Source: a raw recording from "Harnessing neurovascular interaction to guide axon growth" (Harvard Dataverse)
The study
The authors grow microvessels from human brain endothelial cells (hCMEC/D3, unlabelled) and GFP-labelled human brain pericytes in collagen/hyaluronan hydrogels inside microfluidic devices, and test their barrier with a fluorescent tracer.

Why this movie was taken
It is one of several stage positions recorded in a barrier assay with and without thrombin; fields from one device may overlap, and not every field need contain a lumen. Here the gel is low-hyaluronan (concentration not given), grown without flow to day 5. 4-kDa FITC-dextran with 10 U/mL thrombin, which the authors use as their negative control for barrier integrity, is perfused through the gel outside the vessels at 1 µL/min (cells, dye and mixing inferred from the paper). Single live confocal plane; grey is 488 nm fluorescence, with GFP (bright cells) and dextran (diffuse) sharing one channel. Cells or lumens that exclude dye look dark. 61 frames, 60 s apart, 0 to 60 min; time 0 is frame 1 and perfusion onset is unrecorded. 0.82 µm/pixel. Smoothed, shrunk, fixed contrast, gamma 0.7. Not registered: gel or focus drift can move cells or take them out of the plane.

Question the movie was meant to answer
How does dextran distribute over time between the gel and any cells or lumens in this plane during perfusion with thrombin?

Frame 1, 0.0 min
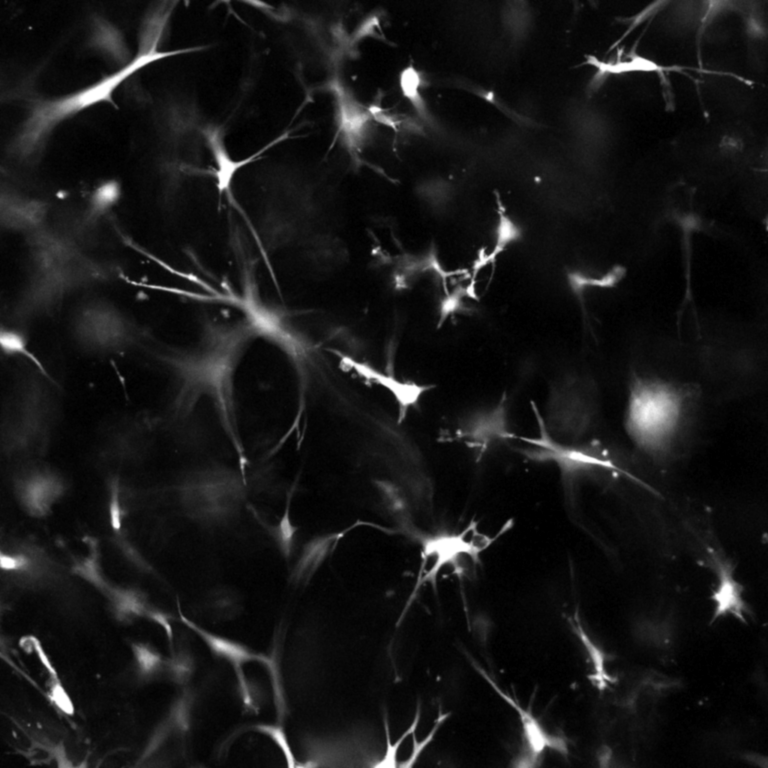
The GFP-labelled brain pericytes are spread through the gel as stellate and spindle-shaped cells, with long branched processes reaching tens of micrometres from bright bodies. Several carry blebs or beads along a process, which could reflect remodelling or stress. The hCMEC/D3 endothelial cells share this gel but carry no label, so any tubes they have formed cannot yet be seen. One pericyte left of centre arches two processes around a dark space, perhaps gripping a vessel, but empty gel would look the same.

In brain capillaries, endothelial cells seal their borders with tight and adherens junctions, and pericytes on the outer wall support that barrier. In other endothelia, thrombin cleaves PAR1 and drives RhoA-dependent actomyosin contraction, which pulls junctions apart within minutes. Here dextran arrives from the gel side: a sealed lumen should stay dark as the gel brightens, while a leaky one should fill. A 4-kDa tracer is small enough to pass through modest gaps.

For now the gel between cells is nearly black, so little dextran has reached this plane, and the hazy patches are probably out-of-focus pericytes. This is effectively the pre-tracer baseline, and it says nothing yet about barrier function.

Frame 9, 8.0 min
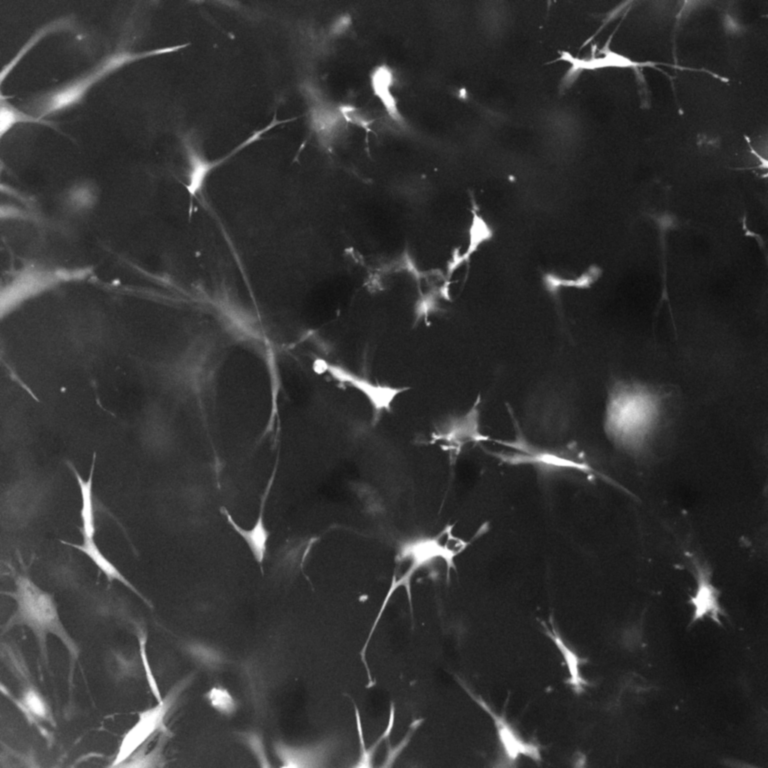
Dextran is now entering the gel, and it arrives unevenly. The spaces between pericytes begin to brighten at about 3 min and turn clearly grey by 7-8 min, when gel on the left is already about twice as bright as on the right. Dye is therefore probably supplied from the left. A 4-kDa tracer should diffuse around cells within minutes, and interstitial flow probably helps carry it.

Against this grey, faint dark patches emerge that were invisible before, including one below the mid-field pericytes and one beside the beaded process cluster. These exclude dye, so they could be unlabelled endothelial cells or closed lumens, but none has a clear vessel outline. The space inside the pericyte arch has brightened too, level with the surrounding gel, which weakens the idea of a sealed vessel there.

Pericytes shift left together by about 20 µm, and new ones come into focus at lower left, so the gel is probably deforming or drifting as perfusion proceeds. Thrombin-driven contraction cannot be separated from that.

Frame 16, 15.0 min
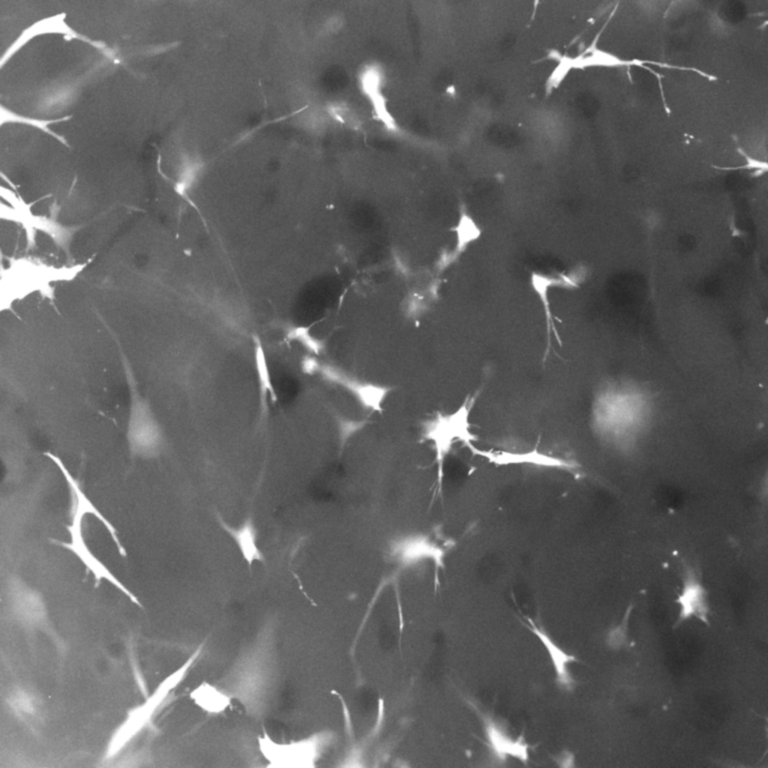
Dextran keeps accumulating in the gel, which roughly triples in brightness between 8 and 15 min and stays brighter on the left than the right. Dye therefore still arrives mainly from the left.

Against this background, many dye-excluding bodies stand out. Most are rounded and roughly 15-30 µm across, the size of single cells, so they are probably unlabelled endothelial cells whose membranes keep dextran out. A few are larger, up to about 50 µm, such as the one beside the mid-field pericytes; these could be cell clusters or closed lumens. Elongated shapes are present too: a thin dark strand runs up from a pericyte at the left edge, and a tapered, branched body lies at the right edge, both possible endothelial cords. All stay darker than the gel, with no sign of abrupt filling, but without a visible wall they cannot report junctional sealing under thrombin.

Some pericytes lie against dark bodies, including the star-shaped one near mid-field, which may reflect pericyte-endothelial contact. Its apparent spreading, like the sharpening of left-hand pericytes, comes mostly between 8 and 12 min as other cells blur, indicating a focal shift rather than contraction or growth.

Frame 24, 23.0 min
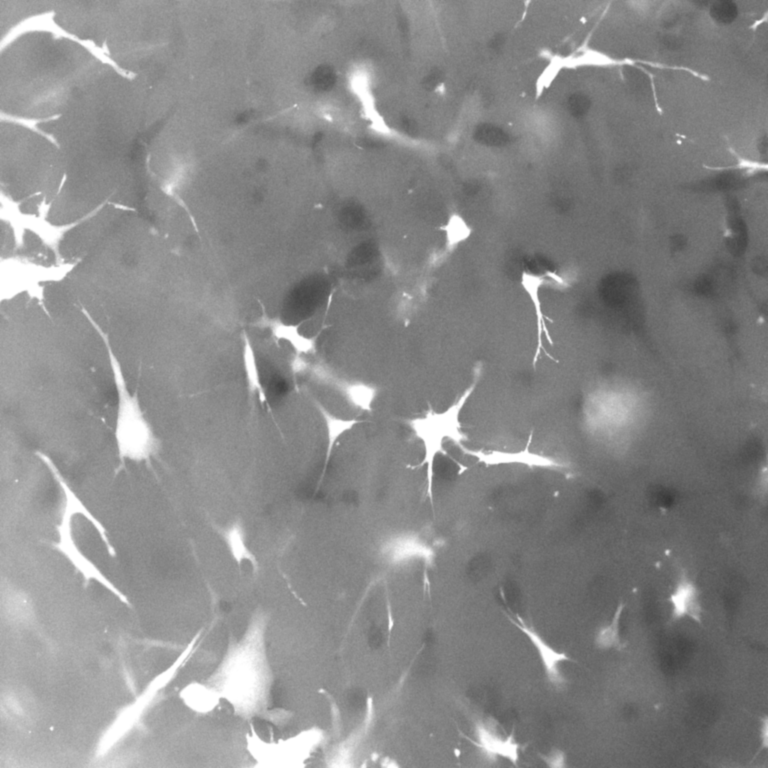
Dextran keeps loading the gel, nearly doubling its brightness from 15 to 23 min, while the left, especially the lower left, stays ahead of the right. That lasting gradient fits continued supply from the left, with diffusion or slow interstitial flow not yet evening it out.

The brighter gel sets off more of the dye-excluding bodies. Besides round ones, several are elongated or tapered, including one under the pericyte at the right edge and one with a tail right of centre. Some are probably spread or cord-forming endothelial cells. The largest oval, beside the mid-field pericytes, greys slightly relative to the gel but remains at about half its brightness. Other bodies grey as much or more, and one near the bottom edge disappears into the gel, while the tailed body holds steady. Such uneven paling fits cells moving out of the plane, so it shows neither leakage nor a sealed lumen.

Pericytes keep drifting left, and several cell bodies sharpen as other cells' long processes fade, so the focal plane is still shifting. Cells on the left move a little farther than those on the right, so the gel is stretching slightly rather than being pulled together; no thrombin-driven contraction can be identified.

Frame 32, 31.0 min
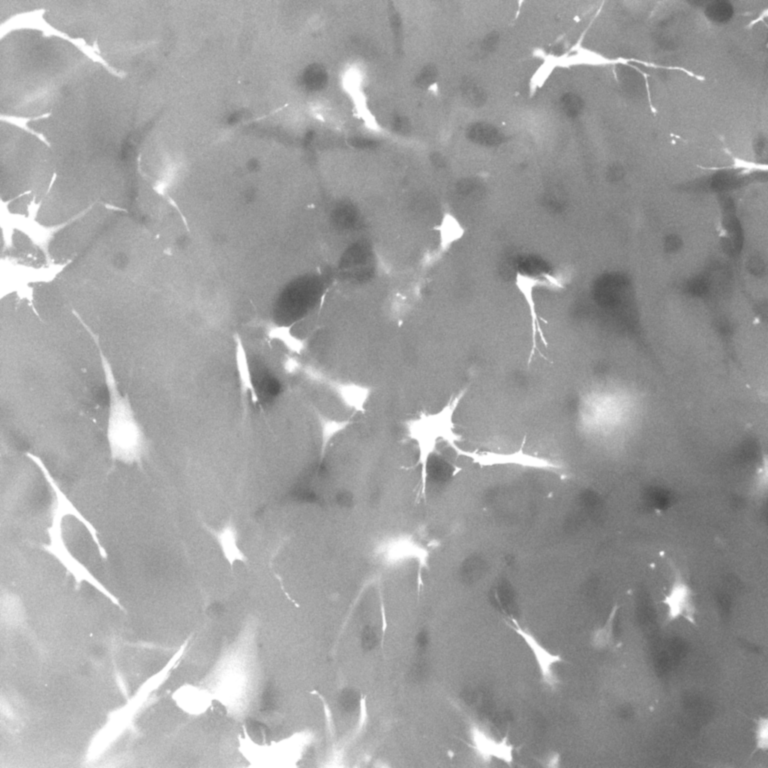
Dextran continues to fill the gel through 31 min, at little more than half its earlier pace. The right side brightens too, though the lower right still lags, so supply from the left has not yet evened out.

With more dye around them, the excluding bodies look more clearly connected. A dark strand over 100 µm long, faint before, runs beneath the upper mid-field pericyte, with a thin branch descending toward a round body. The slender strand to its left is now visibly branched and reaches down to a pericyte at the left edge. These are probably endothelial cells joined into cords, although GFP-negative pericytes could look similar. No open lumen is resolved.

The large oval remains dark after more than 20 min in visible dextran. A 4-kDa tracer should cross tens of micrometres in seconds to minutes, so a freely leaky lumen should have filled. A solid cell cluster or a sealed lumen remains possible.

Pericytes keep drifting left, those on the left by about 7 µm and those on the right by about 5 µm, so the gel still stretches slightly rather than compacting. The star-shaped cell's upper arm and other processes fade as the strands sharpen, indicating a focal shift rather than retraction.

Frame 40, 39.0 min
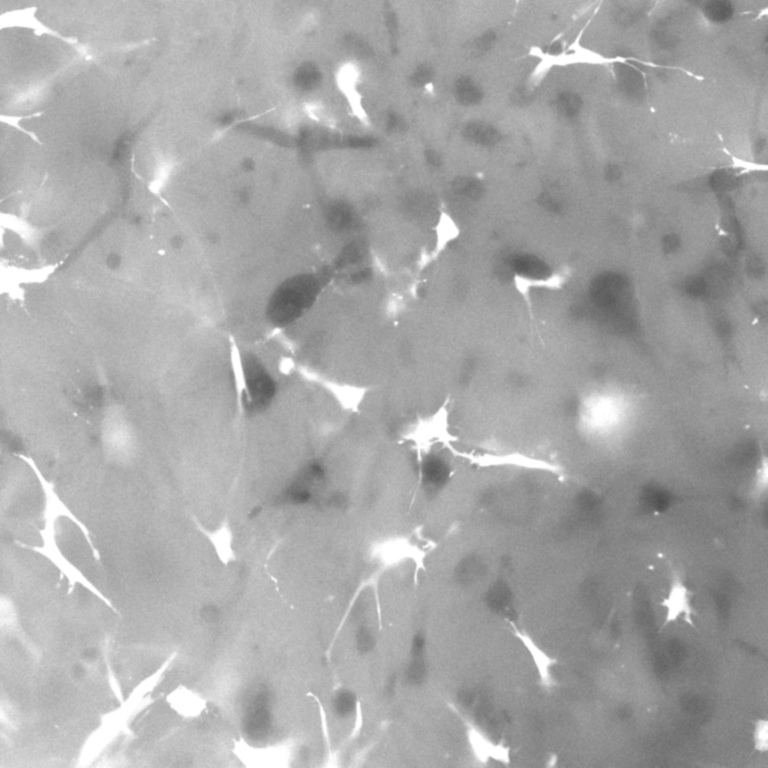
Dextran is still loading the gel, but the change from 31 to 39 min is modest. The lower right remains dimmer than the left, so the gel has not equilibrated.

The clearest gain is in the excluding bodies. The strand beneath the upper mid-field pericyte is now a sharply edged, fairly even band about 140 µm long with a side branch, and the strand to its left is still traceable down to the pericyte at the left edge. This shape strengthens the case for multicellular endothelial cords or narrow tubes, perhaps with pericyte contact. Both stay dark inside with no dye-filled core, so no leak is visible, but a solid cord would look the same.

The large oval also stays dark. A dark body flanking the upright spindle-shaped pericyte has become broader and clearer, and one pericyte to its left has steadily blurred. Pericytes still drift left, by about 5 µm on the left but only 2 µm on the right, so the gel stretches by about 1%. Contracting cells would be expected to compact it. The gradual changes in cell outline fit a moving focal plane better than new growth or thrombin-driven contraction.

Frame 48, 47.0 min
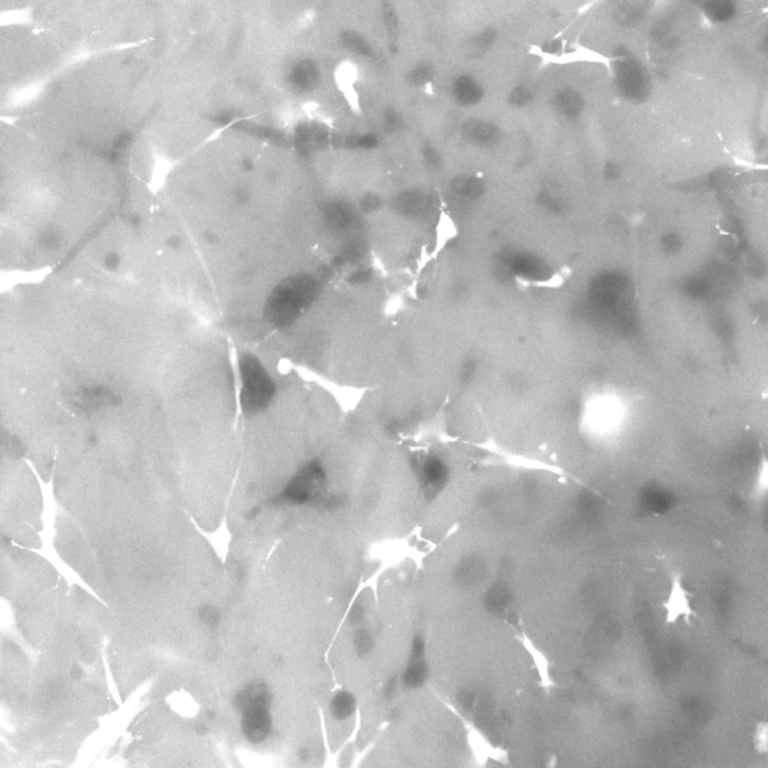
Dextran is still accumulating in the gel, somewhat faster than over the previous interval, with the lower right still the dimmest, so supply remains uneven at 47 min.

More of the excluding bodies now resolve as individual cells. The angular one below mid-field takes on a sharp, tapering outline with small pale spots inside, probably a spread endothelial cell with vesicles or gaps. A blurred body near the bottom edge separates into two touching lobes, likely two cells. The upper strand looks less like the even band I described at 39 min: it now has thicker and thinner stretches, which favours a chain of cells over a uniform tube. The large oval is slightly paler and mottled but still darker than the gel. That could be its upper or lower surface entering the plane or slow dye entry, and it shows no abrupt filling.

The upright spindle-shaped pericyte's thin processes now reach toward pericytes above and below, suggesting contact. As these appear, the star-shaped pericyte fades gradually, while sideways drift is small, so focal shift explains this better than growth or thrombin-driven retraction.

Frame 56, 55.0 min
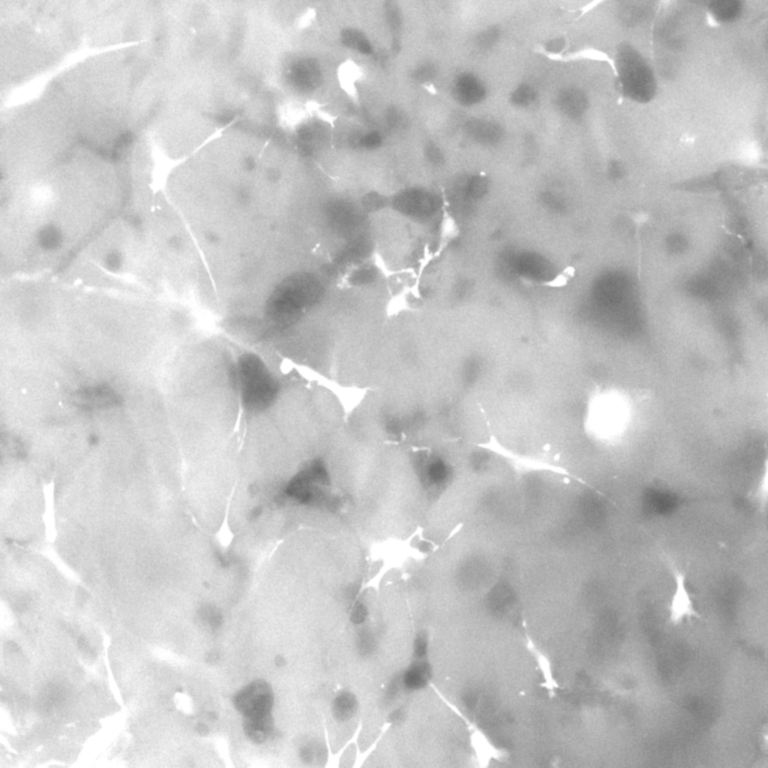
Dextran keeps loading the gel slowly, and the lower right is still dimmest at 55 min, so the left-right gradient has lasted through the assay so far.

The large oval looks paler and mottled again, but its edge softens too, while the dark body just below it, flanking the upright spindle-shaped pericyte, keeps its contrast with the gel. That favours the oval leaving the plane over dye entering it, so it still gives no evidence of a thrombin-induced leak. The upper strand fades into separate patches, probably for the same reason, not because cells came apart. To its lower right, a small round body and a larger oval sharpen, joined by a narrow neck, which suggests two linked endothelial cells.

A hazy pericyte left of centre gradually resolves with long processes, one running toward the beaded pericyte beside it. At upper right, a pericyte process curves along a dye-excluding cell that has darkened as it came into the plane, a likely contact. The star-shaped pericyte almost vanishes meanwhile, and the earlier leftward drift is now a slight rightward one, so focal shift still explains these changes better than growth or contraction.

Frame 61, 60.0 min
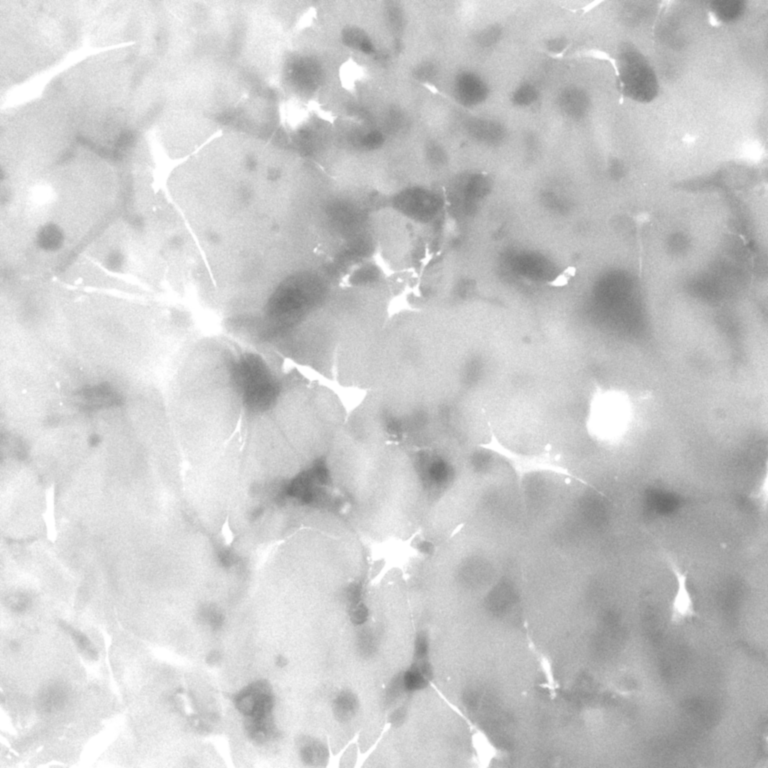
Dextran is still loading the gel slowly at 60 min. The lower right remains dimmest, at roughly two-thirds of the lower left, so the hour ends without equilibration.

The dye-excluding body flanking the upright spindle-shaped pericyte now softens at its edge but barely pales inside. Its blurring resembles the large oval's earlier change, so both are probably leaving the plane. Fine dark lines beneath it, already faint at 55 min, become clearer and run toward the angular cell below; these may be thin endothelial protrusions, though collagen folds could look similar. The oval in the linked pair shows more mottling, perhaps organelles or vesicles.

The pericyte left of centre shows its two leftward processes more sharply, and the elongated pericyte that lay beside the star-shaped cell reveals a descending branch that was hazily visible at 0 min. Meanwhile the beaded pericyte's upper arm and several lower-left pericytes fade, again favouring focal shift over growth or thrombin-driven contraction.

Overall, dextran fills the gel around cells that mostly exclude it. No lumen with a visible wall was resolved, so this field cannot show whether thrombin opened the barrier.

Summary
GFP-labelled brain pericytes spread branched processes through the gel, among unlabelled cells that are probably endothelial. Dextran reached this plane at about 3 min, brighter on the left from the start. It loaded the gel fastest between about 8 and 23 min, then more slowly to 60 min, with the lower right still dimmest, probably because supply comes mainly from the left. Cell membranes kept dye out, revealing round bodies and faint strands by 15 min, strands most cord-like at 31-39 min, and tapered or linked cells by 47-55 min.

Thrombin contracts endothelium through RhoA and opens gaps within minutes in other human microvascular cells (PMC6125323), but no such contraction was identifiable here. From 15 min the cells moved apart along the left-right axis, by roughly 4% in all, so the gel stretched rather than compacted. Focus moved away and returned only partly, mainly near the centre: the arched pericyte, its two leftward processes and the beaded cluster seen at 0 min are lost or blurred at 15-31 min and recognisable again at 60 min, while much of the outer field ends at a different depth. Most apparent growth and retraction was therefore focal. The arch's interior, dark at 0 min, matched the surrounding gel by 8 min, so it was probably gel and not a sealed vessel.

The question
This movie answers partly. It shows clearly that dextran fills the gel progressively and unevenly (0, 15, 31, 47 and 60 min) while cell bodies in the plane stay darker. It does not show how dextran divides between gel and lumens, because no lumen with a visible wall was resolved. The large oval and the strands never filled abruptly, but solid cells or cords would look the same. Their later paling and mottling coincide with focal change, and neighbouring bodies darken as they enter the plane. Dark bodies also persist for an hour in two thrombin-free static fields from the same study, so exclusion says little about thrombin, although those gels may differ. Its effect on the barrier therefore remains untested in this field. Pericyte GFP and dextran also share one channel.

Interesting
1. Pericytes recognisable at both 0 and 60 min, including the arched cell, the beaded cluster and the lower mid-field stellate cell, keep broadly similar shapes, and the gel does not compact. Pericytes may resist gross contraction under this thrombin exposure, but could still respond: thrombin-treated rat brain pericytes raise endothelial permeability (PMC5425209). Confidence is moderate, as small changes would be hidden by focus. Registered z-stacks with and without thrombin, plus phospho-myosin staining, would test it.

2. Some dye-excluding cells contain pale spots or rings, as in the angular cell at 47 min and the lower two-lobed pair at 60 min. These could be vacuoles preceding a lumen, endocytosed dextran, or gel seen between cells. Confidence is low. A membrane label, dextran in a separate colour and dye washout would separate these.

3. Pericyte processes meet individual dye-excluding cells, curving along one at upper right (55-60 min) and ending at a tapered one near the bottom (47-60 min). This could be early pericyte recruitment before tubes mature. Confidence is moderate for closeness, low for true contact. CD31, N-cadherin and basement-membrane staining in three dimensions would test it.

